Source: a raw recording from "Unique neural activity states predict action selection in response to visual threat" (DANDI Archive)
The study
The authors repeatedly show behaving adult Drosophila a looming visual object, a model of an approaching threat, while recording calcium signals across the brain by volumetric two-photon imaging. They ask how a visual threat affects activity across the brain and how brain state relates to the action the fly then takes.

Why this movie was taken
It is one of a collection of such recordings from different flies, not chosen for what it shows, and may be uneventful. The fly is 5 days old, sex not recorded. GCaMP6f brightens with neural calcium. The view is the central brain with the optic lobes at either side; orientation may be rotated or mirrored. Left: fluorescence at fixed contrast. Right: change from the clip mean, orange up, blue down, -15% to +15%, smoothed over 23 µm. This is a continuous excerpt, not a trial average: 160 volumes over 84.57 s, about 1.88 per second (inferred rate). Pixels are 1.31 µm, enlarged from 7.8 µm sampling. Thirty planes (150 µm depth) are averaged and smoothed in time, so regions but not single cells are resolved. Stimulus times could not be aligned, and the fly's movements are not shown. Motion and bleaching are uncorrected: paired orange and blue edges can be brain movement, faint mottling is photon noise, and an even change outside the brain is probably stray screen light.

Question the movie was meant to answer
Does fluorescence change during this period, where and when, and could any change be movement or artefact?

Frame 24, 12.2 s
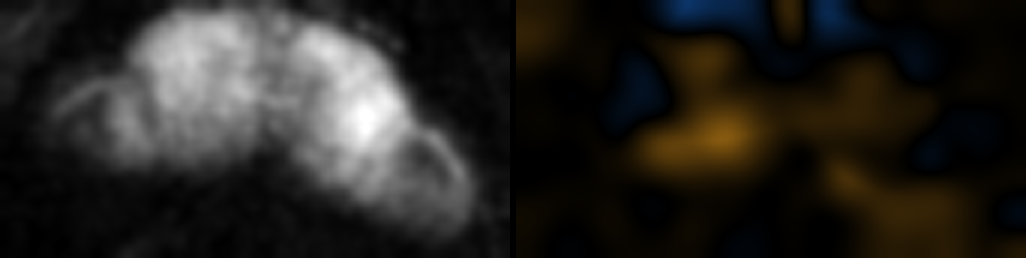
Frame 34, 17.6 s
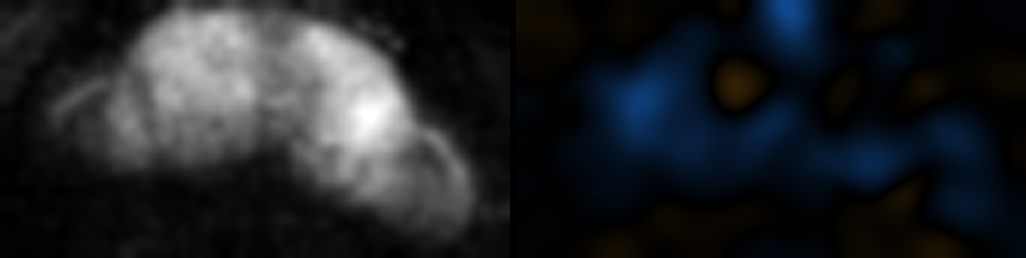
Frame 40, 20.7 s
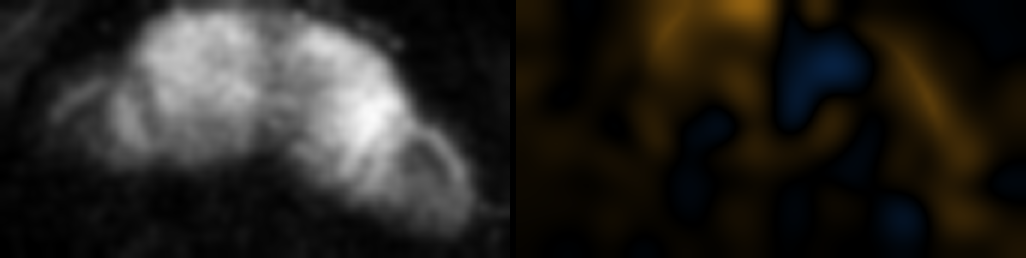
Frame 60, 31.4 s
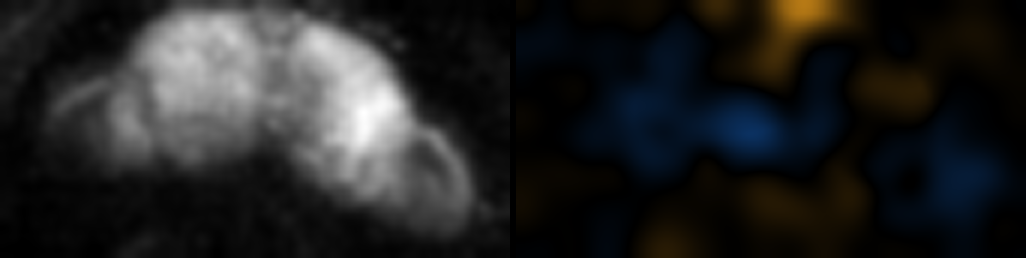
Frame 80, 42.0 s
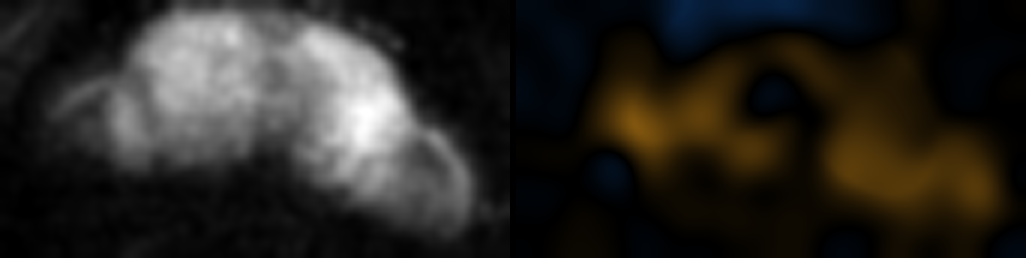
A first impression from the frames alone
Recurrent two-second flashes in one small midline spot that exceed every other change in the clip. The notch rises seven times by 20 to 30% (near 11.2, 23.4, 32.4, 43.6, 51.6, 68.1 and 82.4 s), while most interior changes are a few percent. It starts from a low level, about 9 to 18% below the mean where measured. Amplitude and duration are similar each time, intervals run from 8 to 17 s, and sideways displacement predicts only a few percent. The patch is cut off by the field edge, so we may be seeing only the border of a larger source. If the convex side is dorsal, which the background does not establish, the notch would lie near the pars intercerebralis, whose neurosecretory cells can burst; bursts of such cells are one guess. Equally plausible is non-neural: a contracting muscle, the gut or pulsatile tissue near the midline entering the averaged depth during a repeated act such as swallowing or proboscis movement.

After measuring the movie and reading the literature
A midline brain wedge pulses in one fly
In one fly a small wedge of tissue on the brain's midline brightened seven times by about a quarter to two fifths while the large regions beside it barely changed; hormone-region neurons firing together are the leading guess, but a second fly supports this only weakly and a local movement in depth was not tested.

Three tests that would settle the cause cannot be run here: registration in depth, an inert marker, and behaviour video. The main fly's pulses are well measured; their cause is not.

A wedge of tissue in the midline cleft brightens by 24 to 42% over its median at seven of seven times the first reader listed, every 8-16.5 s, while the large neuropils beside it vary by under 2% SD. None of 1,704 equal-size patches elsewhere varied as much, and the opposite midline cleft reached only 10%. The first reader's one spot is a wedge about 75 by 60 um. An upper part rises at every event, a middle part varies from 2 to 36%, and a right part rises at five of seven.

Movement within the plane is not enough. It explains 12% of the signal globally. I then removed local shift and deformation and took the wedge's shape from one half of the clip to read the other. The shape carried 32% of what remained, against at most 10% in 150 control windows, and rose at six of seven events. Nothing was lost around the wedge, and the rest of the brain did not predict it. Against this, local deformation explains 23% of the window, and the notch correlates weakly with the top edges and vertical motion. Averaging 30 planes could let a structure that moves in depth appear as a pulse.

Repetition is weak. Fly-228 has a wedge of similar shape, inside the field, with four transients up to 27%. But its SD is not above all controls, and in the held-out test 27% of control windows did as well. Four other flies exist only as loom averages and cannot test unlocked pulses. The claim therefore rests on one fly and seven events.

If the convex side is dorsal, which is inferred, this cleft is the pars intercerebralis. Its insulin cells show partly synchronised spontaneous calcium changes in vivo (PMC11893105), and its DH44 cells fire in bursts. I give 55% to a real local calcium signal, 40% to this region's neurons, and 35% to local or depth movement. What would be new is a whole cluster pulsing about every 12 s apart from the rest of the brain. The source's abstract does not mention it; the paper was not found. The unaveraged planes of these two recordings, registered in three dimensions, would decide: cells brightening in place, or a boundary sliding through.

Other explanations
1. Local or depth movement of midline tissue, e.g. with proboscis, gut or abdomen acts (about 35%). FOR: untested in z; weak correlation with edges and vertical motion; deformation terms explain 23-29% of window variance; a moving bright structure entering the averaged depth would need no paired loss. AGAINST: 6 of 7 events survive in-plane motion removal, with a footprint unlike 150 controls; no relation to interior components; concave-side midline cleft only 4.9% SD.
2. Calcium in glia, muscle or other non-neural midline tissue (about 8%). The driver is not stated in the record; not excluded.
3. Loom-driven response (about 3%). AGAINST: seven event times not locked at 7.5-7.6 s (R about 0.3, p about 0.5; a period taken from other flies, and only 7 events). In fly-228 power near that period is raised 3.2-fold in the notch, but 4.2-fold in a control patch. No midline response above about 1% in 4 of 4 averaged flies.
4. Noise, stray light, resampling or display scaling (about 2%). The averaging, smoothing and 3-fold subsampling lengthen events and hide depth, but do not make a wedge alone pulse; 0 of 1,704 control patches did.

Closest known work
Nearest: PMC11893105 (passages opened). In vivo imaging of 13 PI insulin cells without stimulation shows spontaneous calcium changes that follow spikes and bursts and are synchronised among some cells. Same: partly synchronised, unequal activity. Left as possibly new: repeated pulses of a whole midline cluster about every 12 s, standing out in a brain-wide recording of a behaving fly.
PMC11778929 (passages opened): DH44 PI cells fire burst-like in vivo (60% of intervals below 0.5 s); single-cell electrophysiology, shorter scale.
PMC6170445 (passages opened): DH44 calcium oscillations or tonic responses to amino acids ex vivo; nutrient-evoked.
PMC6395010 (passages opened): near-whole-brain imaging with independent components in PI; no pulse time course in the passages read.
PMC10168698 (passages opened): PI among regions mapped during walk; no such pulses in the passages read.
PMC13657632 (passages opened): neurosecretory connectome; descending and enteric influence, electrical coupling cited.
PMC1803028 (passages opened): no PI passage found.

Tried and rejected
Global in-plane motion and whole-brain gain (12% of notch variance); whole-brain state via interior components (R2 below 0; bulk positive control 0.61-0.84); redistribution from neighbours; loom locking of the seven events. A fit whose footprint came from the same clip was circular and is replaced by the held-out test. Strong replication in fly-228 is withdrawn because 27% of control windows did as well. A right-hand focus with peaks of its own is not relied on.

